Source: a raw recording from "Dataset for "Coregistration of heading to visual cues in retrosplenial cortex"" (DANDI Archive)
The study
The authors image calcium activity in posterior dysgranular retrosplenial cortex of awake head-fixed mice inside a round, air-floated chamber with visual cues on its wall. Heading relative to the wall is changed by a motor, by the mouse's paws, or by turning the mouse. They ask how this cortex aligns the sense of heading with visual landmarks.

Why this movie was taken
It is one of many recordings across mice, cue sets and rotation methods. Here a motor turns wall and floor around female mouse SKKS089; the star-and-bar pattern repeats every 180°. Excitatory neurons express GCaMP6s (Slc17a7-Cre; TITL-GCaMP6s); brightening reports calcium rises from firing. One fluorescence panel, 1.36 µm per pixel, about 650 µm across; 150 frames, 0.4 s apart, 0 to 59.6 s (timed at the paper's 10 frames/s; the file states about 20). Heading stays near 341° until about 30 s, makes nearly a full turn until about 45 s, holds at 338°, then moves again from about 53 s. Cue positions and the lighting at each moment are not given. Each frame averages four raw frames, cropped, lightly smoothed and corrected for sideways motion; focus shifts remain. Contrast is fixed; orientation may be rotated or mirrored.

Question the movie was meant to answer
Does the activity of individual retrosplenial neurons vary with heading relative to the wall cues, and if so, how?

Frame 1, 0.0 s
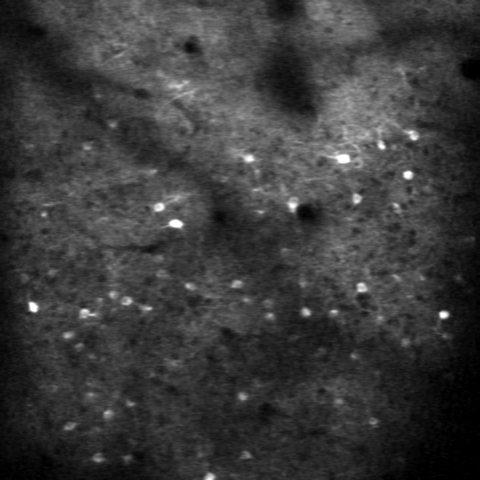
Excitatory neurons of the posterior dysgranular retrosplenial cortex lie here among a dense neuropil of dendrites and axons, crossed by blood vessels that carry no GCaMP6s and so leave dark bands and holes. When a neuron fires, calcium enters through voltage-gated channels and GCaMP6s brightens, then fades over a second or more, so the signal reports recent bursts rather than single spikes. From other work, this cortex receives visual input and head-direction signals from the anterior thalamus, and probably helps anchor the internal compass to landmarks. Turning the wall and floor around a still head moves the landmarks without the vestibular signals of a real head turn. Because the pattern repeats every 180°, a cell following the view alone should respond twice per turn, whereas one keeping a unique heading should respond once.

At present heading is steady near 341°, and only a scattered minority of somata stand out, some with bright processes attached. Several show a ring with a dimmer centre, as expected when the indicator is kept out of the nucleus; many small dark spots in the neuropil are probably quiet or unlabelled cells. One frame cannot separate firing from high resting fluorescence or strong expression, so these cells cannot yet be called heading-tuned.

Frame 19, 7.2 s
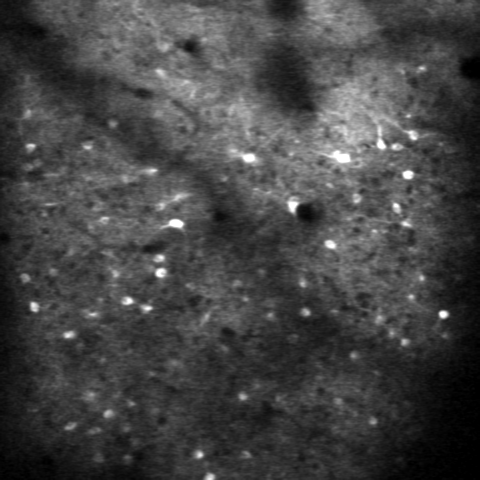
Retrosplenial neurons change which of them are active although heading stays near 341°, so much of this firing is not set by landmark angle alone. A neuron to the right of the round vessel lights up with its long process by 2.4 s, then fades but remains visible, as expected when calcium from a burst spreads into dendrites and clears slowly. Another, below that vessel, appears from 2.8 s and is brighter now, while the soma paired with the bright cell on the left has faded.

From 6.8 s neuropil brightens across the whole field, by about 20% overall and most at upper right, and a group of upper-right somata plus the soma against the vessel flare with it by 7.2 s, after dimming since the start. So broad a rise suggests shared input, perhaps from arousal or movement, which are not shown here. A focus shift may just be starting, but other initially bright cells do not return and vessel outlines hold. A few somata stay bright throughout, through sustained firing or high resting fluorescence. Any heading tuning must stand out against this turnover.

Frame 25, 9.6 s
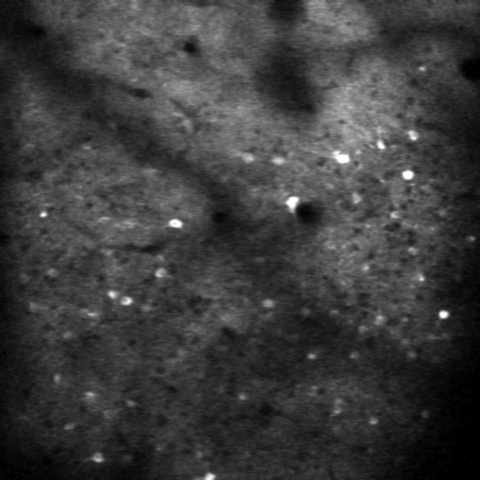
The imaged plane through retrosplenial cortex probably moved in depth here, so much of this apparent change in active cells need not be firing. Between about 7.6 and 8.4 s, many left-side somata, a bright oblique process and the soma below the round vessel fade almost together. Other somata appear at far left, above and left of that vessel, and beside a persistent lower-left cell, and most stay visible to 9.6 s. Small vessels also change: one at left now shows as a longer dark line, and the soma against the round vessel has a different outline. Firing cannot reshape a vessel like that. The speed of the losses alone would not decide it, since in other GCaMP6s mice somatic signals fall by half in roughly 0.4 to 1.8 s (PMC4177405).

A few large bright somata persist, probably spanning both planes. Real bursts may be mixed in, but I would now weaken the 7.2 s reading: its turnover may also partly reflect depth movement. The shared brightening came first and the plane moved just after it, perhaps as the mouse roused and moved. With heading still near 341°, nothing here shows heading tuning.

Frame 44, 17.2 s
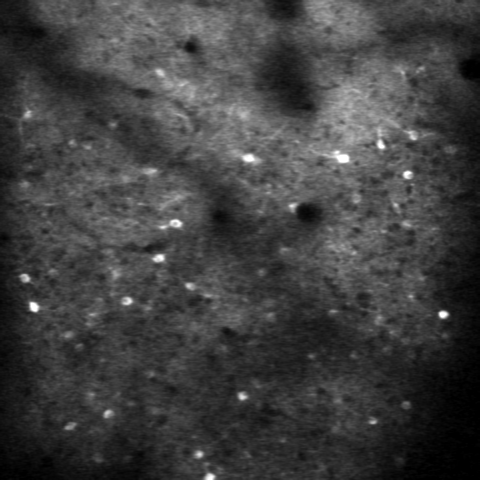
Retrosplenial neurons at upper right go through another shared decline and recovery with heading still near 341°. The soma against the round vessel and its bright neighbours fade over several seconds and are dimmest around 14.8 to 16.4 s. Two field-wide neuropil rises interrupt this. At 13.2 s the left cell flares but most of the upper-right group responds weakly; at 16.8 s a slightly smaller rise recruits that group more strongly, with fine processes showing by 17.2 s. A shared input thus seems to engage different neurons on different occasions. The slow fall and quick return fit calcium clearance followed by new bursts, and the vessels barely change during either rise. This partly restores the shared-input reading I weakened at 9.6 s; arousal or movement could be the source, but neither is shown.

The plane probably moved part-way back between about 10 and 12 s, when several left-side and lower somata are lost while others appear, and then held fairly steady. The bright spot beside the left cell is a process or small body close against it, while the cell's earlier partner stays faint. Two far-left somata brighten by 12.0 s and stay visible, through sustained firing or the new plane. None of this follows heading.

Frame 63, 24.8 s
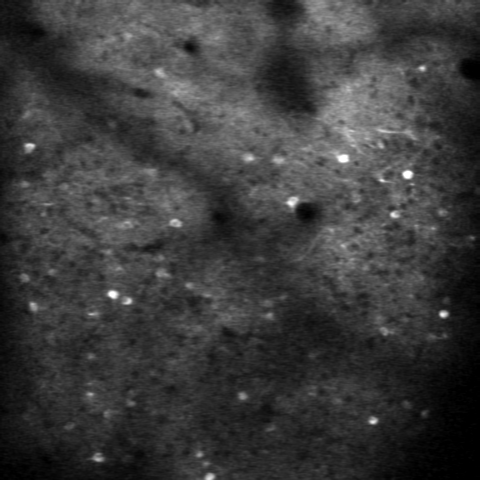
Retrosplenial neurons repeat the shared fade and recovery with heading still near 341°, and then the imaged depth probably shifts again. The soma against the round vessel stays weak and several upper-right cells fade until about 21.2 s; neuropil then brightens across the field at 21.6 to 22.0 s, and by 22.4 s the upper-right group and nearby fine processes brighten. One soma to their right nearly vanishes, then returns strongly and stays bright to 24.8 s, as expected for a fresh burst or series of bursts.

From 22.4 s the vessel pattern starts to change, and by 23.6 s somata reappear above and left of the vessel and beside the persistent lower-left cell, where cells emerged in the earlier depth shift. The tissue seems to go only part-way to that second plane. As at 7.2 s, the shared brightening comes first and the depth shift follows within a second or two, as if one change in the animal's state drove both. The two far-left somata also dim, so their brightness since 12.0 s may have partly reflected the plane, not only sustained firing. By 24.8 s an upper-right process and a soma right of the vessel stand out, through firing or depth. This turnover precedes the main rotation, so it cannot show heading tuning.

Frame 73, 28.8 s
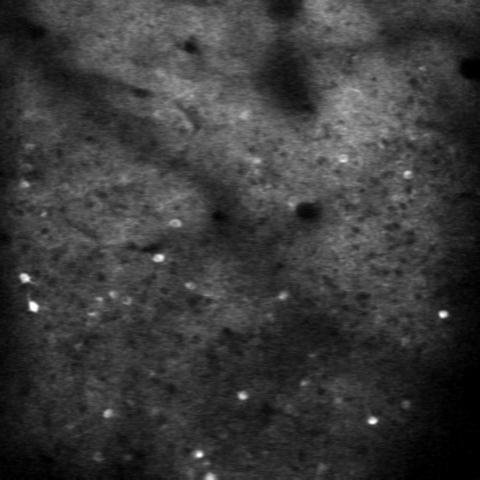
Retrosplenial neurons hand activity from one set of cells to another while heading is still near 341°, partly through separately timed bursts. The lower of the two far-left somata brightens from 25.6 s, is intense by 26.0 s and shows a short process. The plane is moving back toward its earlier depth over about 25.2 to 26.4 s, so refocusing may explain much of that return. Its upper neighbour stays dim until 28.0 s and is bright by 28.8 s, when the plane is steady again, so firing is the likelier cause there.

Below the left oval patch of neuropil, another soma is fainter at 26.8 s, bright by 27.6 s and slightly weaker at 28.8 s, as expected for a burst whose calcium is starting to clear. Meanwhile the upper-right group declines again, its processes vanishing first and its somata fading over seconds, as in calcium clearance without new bursts. These changes just before the main rotation warn against crediting later ones to heading from one turn alone.

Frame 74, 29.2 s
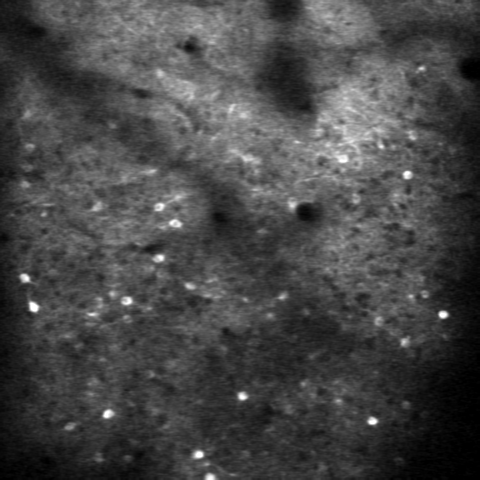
Retrosplenial neurons and the surrounding neuropil brighten together within 0.4 s, just before the main rotation, probably because shared excitatory input arrives. Neuropil rises by about a fifth across the whole field, from the left oval patch to the lower cortex, and most strongly at upper right, where fine processes and the soma against the round vessel also strengthen, reversing the decline at 28.8 s. Such a fast rise fits calcium entering many dendrites, axons and somata at once. Arousal or movement could drive it, but neither is shown.

Across the vessel band on the left, a ring-shaped soma emerges with its process, and the ring-shaped soma just below it brightens. Several lower-right somata also appear. The pattern of vessels and dark spots hardly changes in this step, so depth movement probably contributes little, though it could help the few cells that appear as whole rings. The upper far-left soma does not brighten, so the response is not uniform; its lower neighbour is already too bright in the image to show a change.

Heading is still near 341°, so a changed landmark angle is unlikely to be the cause.

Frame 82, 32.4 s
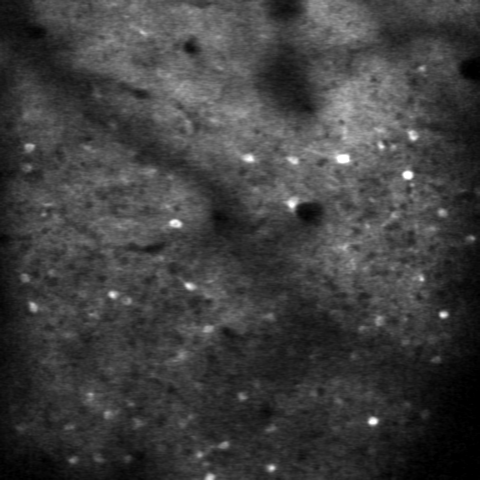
Several retrosplenial neurons build to strong firing around the time the wall starts to turn, and the imaged plane then shifts in depth. The soma against the round vessel, the bright upper-right soma, the one level with it to the left and the left cell below the fading ring are all rising by 29.2 to 30.0 s, with heading still near 341°, and are bright by 30.4 s. Other somata still mark the same plane, so firing is the likelier cause. Processes join the upper-right soma by 30.8 s, while nearby neuropil stays slightly below its 29.2 s peak, so these cells outlast the general rise.

Because the rise begins before the landmarks have visibly moved, it is better read as a continuation of the shared event at 29.2 s, with arousal or motor vibration as possible sources, than as a response to the wall; this group also brightened earlier with heading still. One onset cannot show heading tuning.

From 30.8 s the vessel pattern begins to change. By 32.0 s many lower and left somata are lost, others emerge, and the thin left vessel is longer, as at 9.6 s, so for a third time a depth shift follows a shared brightening. The two far-left somata had been fading since about 30.4 s, so calcium clearance probably contributes there. The soma against the vessel peaks around 30.8 to 31.2 s, then weakens.

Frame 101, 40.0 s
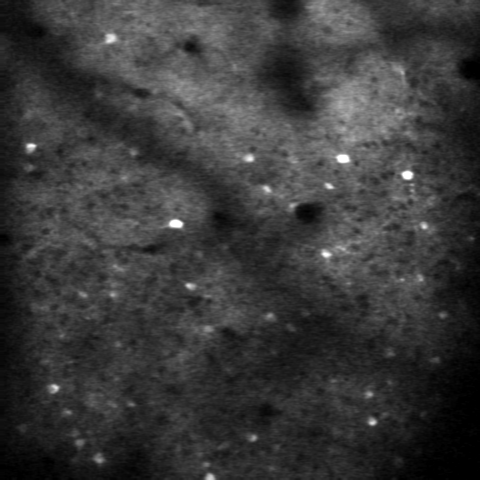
Retrosplenial neurons brighten in sequence as the wall turns, as heading tuning would predict, but the imaged plane also slides slowly in depth over the same seconds, so the order cannot be credited to heading. From about 32 s the pattern of vessels and dark spots departs steadily from its earlier state and is far from it by 40.0 s, while both far-left somata sink to background. The upper-right soma's processes are strongest near 33.6 s, then fade, while a lower-left soma brightens to about 35 s and decays, and an upper-left soma emerges from 34.8 s. The left cell and the soma against the round vessel dim together by 34.8 s and recover together at 36.0 s, then part: the vessel-side cell fades, whereas the left cell stays intense to 40.0 s. That divergence suggests separate firing rather than one shared rise.

A soma near the left margin, above the two far-left ones, flares within about a second to 38.8 s, which fits a burst. Somata also appear above-left of and below the vessel. Neither stood out in the earlier planes, so a new depth is as good an explanation for them as firing.

If the motor is steady, the pattern repeats about every 7.5 s. The vessel-side cell's two peaks are only about 5 s apart, and it also cycled with heading still, so it gives little support for a twice-per-turn visual response.

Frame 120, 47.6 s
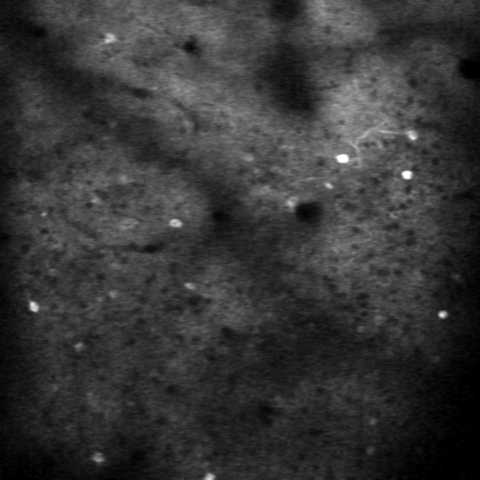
Retrosplenial neurons continue brightening at separate times through the last part of the turn while the imaged plane slides back, then an upper-right group shares a burst near its end. The soma above-left of the round vessel is intense from 41.2 to about 43 s and then decays, while its counterpart below the vessel fades earlier. That parting suggests separate firing, but the cell is bright only while the plane is furthest from its starting depth, so a single pass cannot show that it prefers one heading. At 41.6 s neuropil brightens across the field as the plane starts back.

At 44.8 to 45.2 s, as rotation ends, the vessel-side soma, a right-hand upper soma and upper-right neuropil brighten together, then fade at different rates. Neuropil on the left barely changes, so this input looks local. The far-right soma, weak around 40 s, is bright again within 0.4 s at 44.4 s. Motor stopping or arousal could contribute.

The left cell decays to a ring by 47.6 s, as expected for calcium clearance, while the lower far-left soma returns from 47.2 s; its upper neighbour does not. The far-right and lower far-left somata were bright near this heading before the turn and weak in its middle, as heading preference would give. The plane's departure and return would give the same, and the far-left cell also dropped out with heading still, so heading alone does not explain it.

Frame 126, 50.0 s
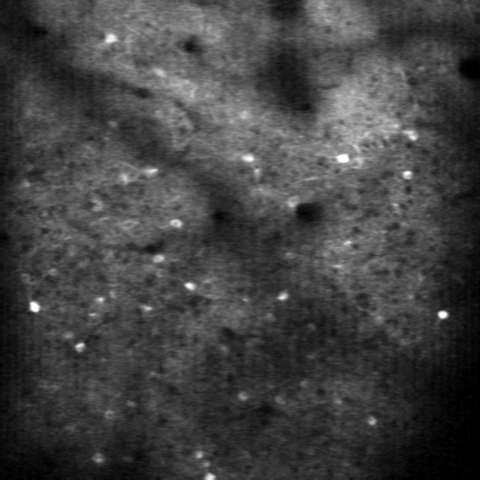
The brain starts to move under the microscope here, and shared firing probably rises with it. The intense upper-right soma and the left cell fade gradually or hold until 48.8 s. At 49.2 s the tissue is displaced sideways by at least 8 µm, largely corrected in the picture, and blurs; the upper-right soma drops to about half, along with its neighbouring process, and largely recovers by 50.0 s, as expected for a cell moved out of focus and back. A far-left soma shows strongly only at 49.2 s, and the thin left vessel is shorter by 50.0 s, which also fits movement.

Neuropil brightens by about a tenth at 49.2 s and again at 50.0 s, when many somata on both sides of the vessel band and many lower ones brighten too, resembling 29.2 s. Blur spreads light without adding any, so shared input linked to arousal or movement probably contributes, but neither is shown.

Heading is holding near 338°, so landmark motion is not the trigger. The soma above-left of the round vessel stays near background through this shared burst; the one that brightens above it is the cell level with the upper-right soma. The mid-turn cell was therefore not recruited again here, although the plane also differs from its depth at that time.

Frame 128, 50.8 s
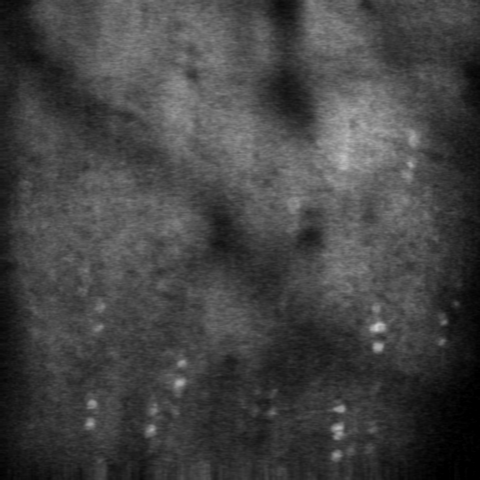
The brain jerks under the microscope here, most likely because the mouse moves vigorously, so the sudden loss of active cells at 50.8 s is not retrosplenial neurons falling silent. Nearly all the familiar somata vanish together within 0.4 s, which calcium clearance would hardly do. The round vessel shows a doubled outline displaced by up to about 37 µm, and different lower somata appear as stacked pairs or triplets about 27 µm apart, probably the same cells caught at several positions in the averaged raw frames. Uneven motion correction among those frames may add to the stacking. Tissue has moved both sideways and in depth, and brightness at this moment cannot be read as firing.

Just before, at 50.4 s, the soma against the vessel and the right-hand upper soma brighten strongly while the vessel keeps its shape, so a real burst is likely there. The shared rise does not clearly come before all movement, because tissue was already displaced when neuropil first brightened at 49.2 s. Arousal that drives both firing and movement, or feedback from the movement itself, would fit, though behaviour is not shown. Heading is still near 338°, so landmark rotation is not the cause.

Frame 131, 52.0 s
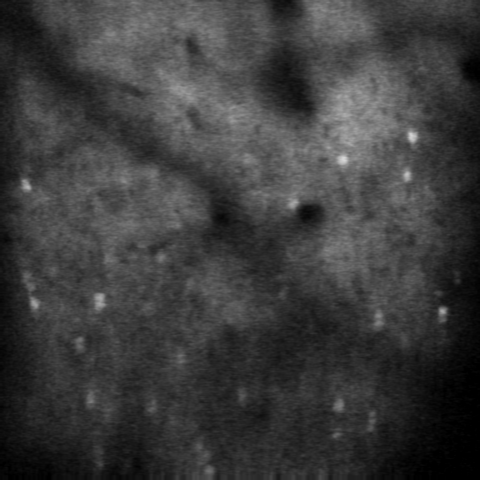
The brain probably keeps moving until about 51.6 s and then begins to settle, so retrosplenial neurons become readable again without necessarily having fired anew. At 51.2 s the vessel is distorted and displaced, and the lower somata still appear as repeated copies, now spread obliquely. By 51.6 s the vessel is smeared almost away, and a different set of somata shows, as expected if the tissue shifts both sideways and in depth.

At 52.0 s the vessel has a single, sharp round outline. The soma against it and a few upper-right somata reappear with it, which supports the 50.8 s reading that they were displaced rather than silenced. Some calcium from the burst at 50.4 s may remain in them, but new firing cannot be excluded. Several lower and edge somata are still stretched or doubled, and many familiar cells are absent, so the original plane has probably not fully returned. Heading is still near 338°, so this interval gives no test of tuning.

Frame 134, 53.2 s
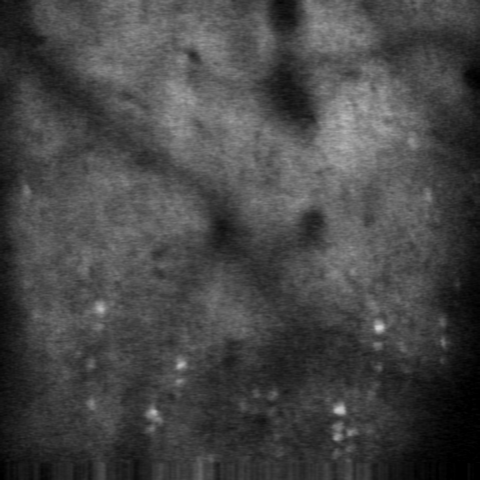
The brain probably pauses at a different depth, then moves again around the time the wall starts turning, so the retrosplenial neurons that come and go here are mainly entering and leaving focus. At 52.4 and 52.8 s the tissue is sharp: neuropil is peppered with small dark spots, probably quiet or unlabelled somata, and a dark vessel branch emerges at upper right. The tissue is nevertheless still pushed sideways by at least 16 to 20 µm, although the picture has been shifted back into register, so this is a sustained displacement rather than a return. Lower somata that were doubled or stretched at 52.0 s become single and intense, as expected when their light stops being spread. Firing cannot be excluded.

The bright soma above-right of the round vessel fades within 0.4 s while the vessel-side cell persists, so the settling I described at 52.0 s was a passage to another plane.

By 53.2 s the vessel is displaced and blurred, its neighbouring soma is lost and lower somata have stacked copies again, partly perhaps because motion correction failed in some of the averaged raw frames. Motor onset may have startled the mouse or shaken the brain, but the mouse could have moved by itself; none of this tests heading tuning.

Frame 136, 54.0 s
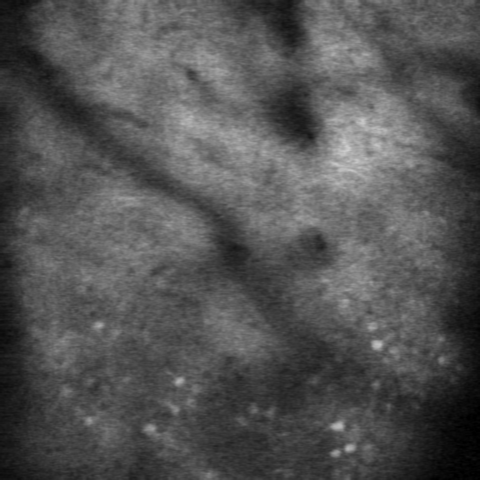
The brain stays displaced and in motion through 53.6 to 54.0 s, while neuropil across the cortex climbs to one of its highest levels in the recording, so shared input to retrosplenial neurons probably rises just as the wall begins its second rotation. At 53.6 s each bright lower soma is spread into a cluster of weak copies while the vessels blur. Its light is shared among several positions, so the dimming is not calcium leaving the cells.

Between 53.6 and 54.0 s neuropil brightens by about 15% over the left, lower and upper-right cortex alike. Blur cannot add light, so calcium entering many dendrites and axons is likely, although a change to a brighter depth could contribute. Arousal accompanying the movement, or the start of wall motion, could drive it; neither can be separated here.

By 54.0 s most lower somata are more compact, and the long oblique vessel has become a darker, continuous trough, but streaking remains, so the fine "processes" at upper right may be smeared neuropil. The round vessel is faint and about 36 µm from its original position, shown without effective motion correction at this moment. The vessel-side soma and the other bright cells above it remain absent, which says nothing about their response to the moving landmarks.

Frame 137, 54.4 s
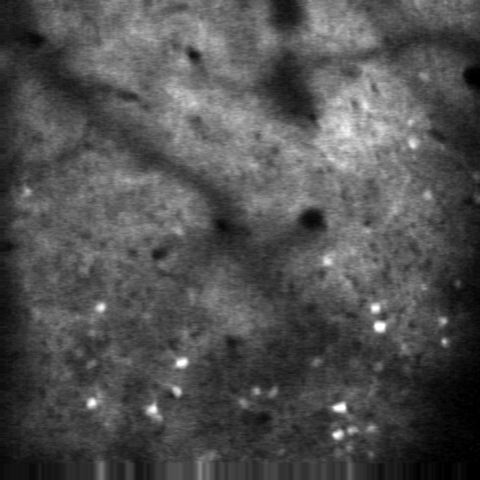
The brain comes close to the depth seen at 52.4 to 52.8 s, so the retrosplenial neurons that brighten here are partly returning to focus, but several have probably also fired. Compared with 52.8 s, when vessels and dark spots look much the same, neuropil is about a tenth brighter on the left and over a quarter brighter at upper right, and several lower somata are about twice as bright or more, including one of the closely spaced pair at lower right. Others, including its neighbour, only regain their earlier brightness. A shared burst during the movement at 54.0 s would leave this mixture.

The round vessel regains a sharp edge, the upper-right vessel branch reappears, and small dark spots, probably quiet or unlabelled somata, again pepper the neuropil. The tissue itself has not jumped back: the lower cells' apparent 25 µm shift from 54.0 s mainly reflects motion correction resuming, and the brain is still displaced by at least 30 µm.

Somata also appear below the round vessel and at the far left and upper right, through firing or focus. The vessel-side soma is still absent, so its response to this second rotation remains unreadable.

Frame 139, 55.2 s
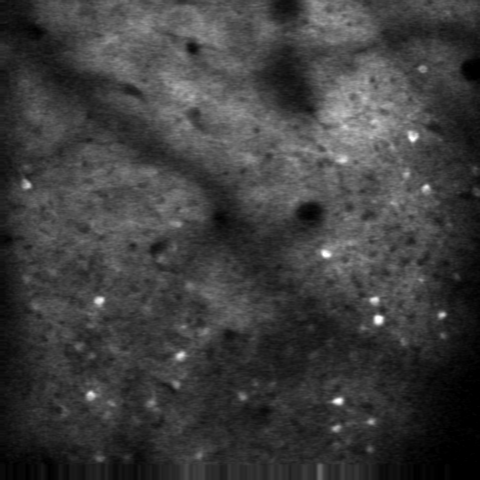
The brain probably settles more slowly now, so retrosplenial neurons are passing gradually through focus rather than being shaken across it, while calcium from the 54.0 to 54.4 s rise clears. The round vessel stays sharp while the tissue drifts about 9 µm back toward its original position, and depth changes only slightly. Several lower somata fade step by step, including the one with a short process, while a soma above-right of the vessel emerges and those at far left and upper right become compact and brighter. One upper-right soma shows a ring. Losses below alongside gains above would fit a slight tilt of the plane, and the dark spots, probably quiet or unlabelled somata, now stand out across much of the right side.

The neuropil dims by about a fifth over the same 0.8 s. With vessels and dark spots almost unchanged, calcium clearing after shared activity is the likelier cause, though a small depth drift may add to it. The emerging somata may also be firing as the wall turns, but with the brain still displaced and the vessel-side soma absent, none can be tied to heading.

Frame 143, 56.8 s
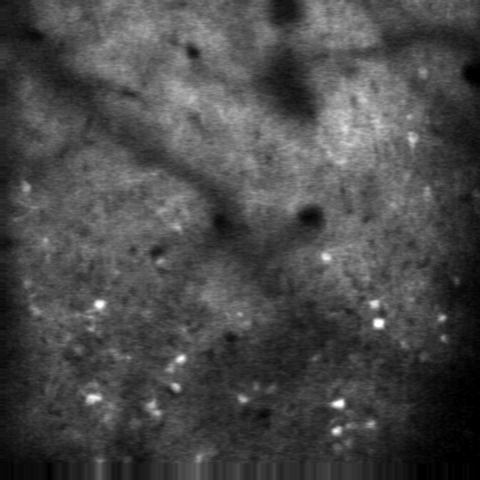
Retrosplenial neurons and neuropil dim together until about 56.0 to 56.4 s, probably as calcium clears while the plane still creeps in depth. The soma below the round vessel and those at upper right and far left fade stepwise. The dark spots stay crisp through 56.0 s, so blur does not cause the early decline, but a small vessel at left changes outline, so depth contributes.

By 56.4 s the dark spots soften, and at 56.8 s the upper-right ones are stretched and some lower somata look doubled: the tissue is moving again, so the settling at 55.2 s was only a pause. Yet neuropil brightens broadly at 56.8 s, and several lower somata recover. Smearing spreads light without adding any, so shared excitatory input probably contributes, though depth could too. Brightening again coincides with apparent movement, as around 50 s, which fits arousal or movement as well as the turning wall; heading tuning remains untestable.

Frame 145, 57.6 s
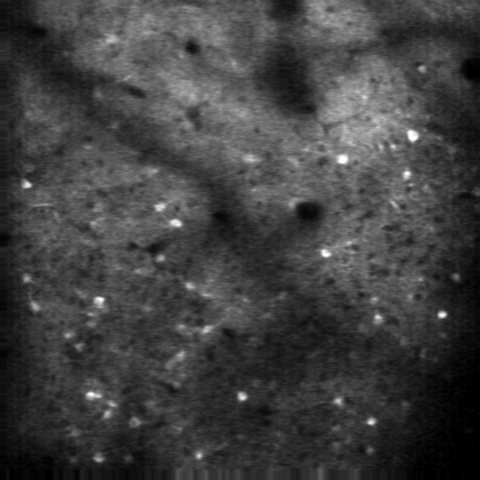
The brain steadies again, and retrosplenial neurons recruited by the shared rise at 56.8 s stay bright before the plane moves in depth. By 57.2 s the dark spots sharpen, and several upper-right and left somata emerge together, including one above-right of the round vessel; some strengthen further by 57.6 s. At 57.2 s the vessels and dark spots still match 55.2 s closely, yet many of these cells are brighter than then, so firing probably contributes. Meanwhile the sideways displacement shrinks to roughly half of its earlier value, and by 57.6 s the plane is changing too: the closely spaced lower-right pair and several other lower somata fade, while a few lower and far-right cells grow brighter. The small left vessel changes from a spot to a short dark bar and a fine vessel branch sharpens at upper right, which firing cannot explain.

The soma below the round vessel intensifies beside a clearer process, so a burst there is possible. A pale patch appears against that vessel, too weak to identify as the earlier vessel-side cell.

Neuropil stays high at 57.2 s and dims by 57.6 s, as expected when calcium clears after a shared burst. These gains cannot be tied to the turning wall.

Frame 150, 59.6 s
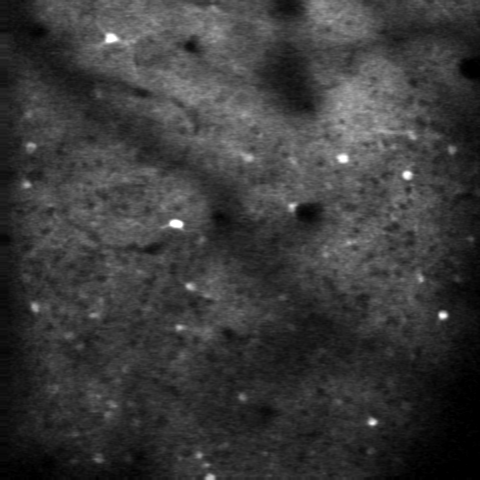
Retrosplenial neurons near the original plane probably come back into focus, and a few may also fire as the wall turns. By 58.0 s the tissue's sideways displacement has almost gone, a curved vessel at upper left lengthens, and the soma below the round vessel and many lower-left cells fade. Dark spots then blur at 58.4 s and sharpen again by 59.6 s, so another brief movement probably occurs within this depth change.

A soma at upper left, fainter at 57.6 s, is intense by 58.4 s and shows processes. It brightens while most cells blur and stays visible afterward, which favours a burst. The same cell was bright during the first turn and again around 48 to 50 s with heading steady, so its activity follows no single heading here. The left cell recovers by 58.8 s and is intense by 59.6 s, while its partner disappears. The vessel-side soma returns at 59.2 to 59.6 s, so the pale patch at 57.6 s was probably that cell; refocusing or firing could explain both returns.

The recording ends here with activity that varies from cell to cell but one nearly full turn, itself mixed with a slow depth drift, and a partial, movement-affected one. Heading tuning remains unresolved; repeated turns with depth controlled would be needed.

